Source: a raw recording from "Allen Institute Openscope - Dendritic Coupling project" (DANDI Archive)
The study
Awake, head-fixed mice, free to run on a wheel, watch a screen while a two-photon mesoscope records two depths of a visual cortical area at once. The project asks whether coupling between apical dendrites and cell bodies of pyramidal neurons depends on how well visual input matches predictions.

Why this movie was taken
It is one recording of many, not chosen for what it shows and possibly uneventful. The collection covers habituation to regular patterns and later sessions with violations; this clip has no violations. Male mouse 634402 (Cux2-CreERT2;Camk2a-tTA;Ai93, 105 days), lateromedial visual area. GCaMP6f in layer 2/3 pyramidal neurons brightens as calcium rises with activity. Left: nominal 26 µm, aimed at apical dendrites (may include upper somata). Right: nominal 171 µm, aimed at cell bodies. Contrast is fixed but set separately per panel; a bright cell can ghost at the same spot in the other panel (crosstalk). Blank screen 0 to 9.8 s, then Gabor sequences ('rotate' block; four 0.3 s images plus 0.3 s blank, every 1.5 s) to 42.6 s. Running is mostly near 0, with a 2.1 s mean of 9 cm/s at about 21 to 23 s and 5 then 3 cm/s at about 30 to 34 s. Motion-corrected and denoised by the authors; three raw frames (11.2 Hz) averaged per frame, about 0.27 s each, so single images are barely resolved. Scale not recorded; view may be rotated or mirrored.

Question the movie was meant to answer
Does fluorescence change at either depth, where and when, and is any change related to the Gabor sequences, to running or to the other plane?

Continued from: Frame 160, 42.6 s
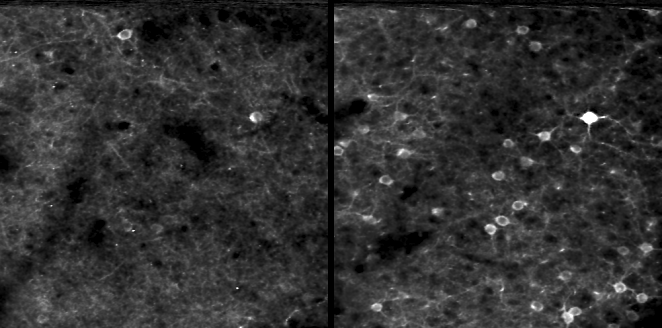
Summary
Layer 2/3 pyramidal neurons integrate synaptic input on their dendrites and fire. Spikes can backpropagate and open dendritic calcium channels, so GCaMP6f may report spiking or local dendritic events. In this movie bright events are mostly sparse and staggered, on top of a weaker neuropil signal that rises and falls together in both planes. During the blank screen, the labelled shallow soma probably fires a prolonged burst from 1.9 s, and a deep soma flares at 6.2 s. After the sequences begin at 9.8 s, two deep somata flare by 12.6 s, then a branching deep neuron at 17.7 s. The shallow soma bursts again from about 21.7 s with its dendrites, which clear before the soma at 24.6 s. A deep dendritic tree fills at 26.2 s, two deep structures flare at 30.5 to 30.8 s and a third at 31.9 s, many processes are active near 32.1 s, and a multipolar cell bursts at 33.5 to 33.7 s. Several shallow segments flash together at 38.8 s, and a deep soma and its dendrites brighten strongly by 42.6 s. Most deep somata change little throughout. Thin branches usually lose calcium before somata.

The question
The movie answers partly. Fluorescence clearly changes at both depths, in individual cells and processes (1.9, 17.7, 24.6, 33.7 and 42.6 s) and, by roughly 10 to 30%, in the shared neuropil. The Gabor sequences evoke no visible population response at onset, and neither plane follows their 1.5 s rhythm. Flares near the fourth image (12.6, 26.2, 30.5, 42.6 s) are mostly in different cells, and two of these structures also flared with the screen blank (6.4 and 4.3 s). Events were somewhat more frequent during sequences than in the single blank period, which cannot be separated from drift. Running is a possible influence. Both bouts contain a neuropil rise in both planes (peaks at 21.9 and about 32 s), and separate events are about twice as frequent as at rest. Two bouts are few, however, and similar rises occurred at 17.7 and 26.5 s without running. No single cell follows running: the shallow soma bursts during the first bout, but also without running at 1.9 s, and stays steady in the second. The two depths therefore share background fluctuations, part of which could be crosstalk or other optical mixing, but coupling of a soma to its own apical branches is unproven. At 17.7 and 26.2 s shallow processes brighten with deep cells, but no trunk is visible. One shallow process and one deep cluster flared together twice (7.2 and 27.3 s), too far apart to suggest one cell. Position-matched blobs (24.6, 33.7, 42.6 s) are probably crosstalk.

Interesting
First, in both bursts of the labelled shallow neuron, the long process stayed bright after fine branches faded, and its distal part peaked about 1 s after them (3.7 and 23.6 s). Branch thickness, excitability or local input could cause this. I am fairly sure of the pattern but not of the cause. Faster imaging with somatic voltage recording and branch-targeted glutamate uncaging could separate these.

Second, a deep beaded process was bright at the start and again from 11.8 s, peaking at 14.2 s with beads across the vessel-like band. It may be a pyramidal axon filled by spike trains. Confidence is moderate; reconstructing it in a volume stack, with a presynaptic marker, would test this.

Third, separate shallow segments flashed together at 38.8 s with no active soma visible beside them. One tuft may have had a dendritic event or received backpropagating spikes, or several cells may have shared input. Confidence in the synchrony is good, in its source low. Sparse labelling with tracing to the soma, plus blocking NMDA receptors locally, would help distinguish these.

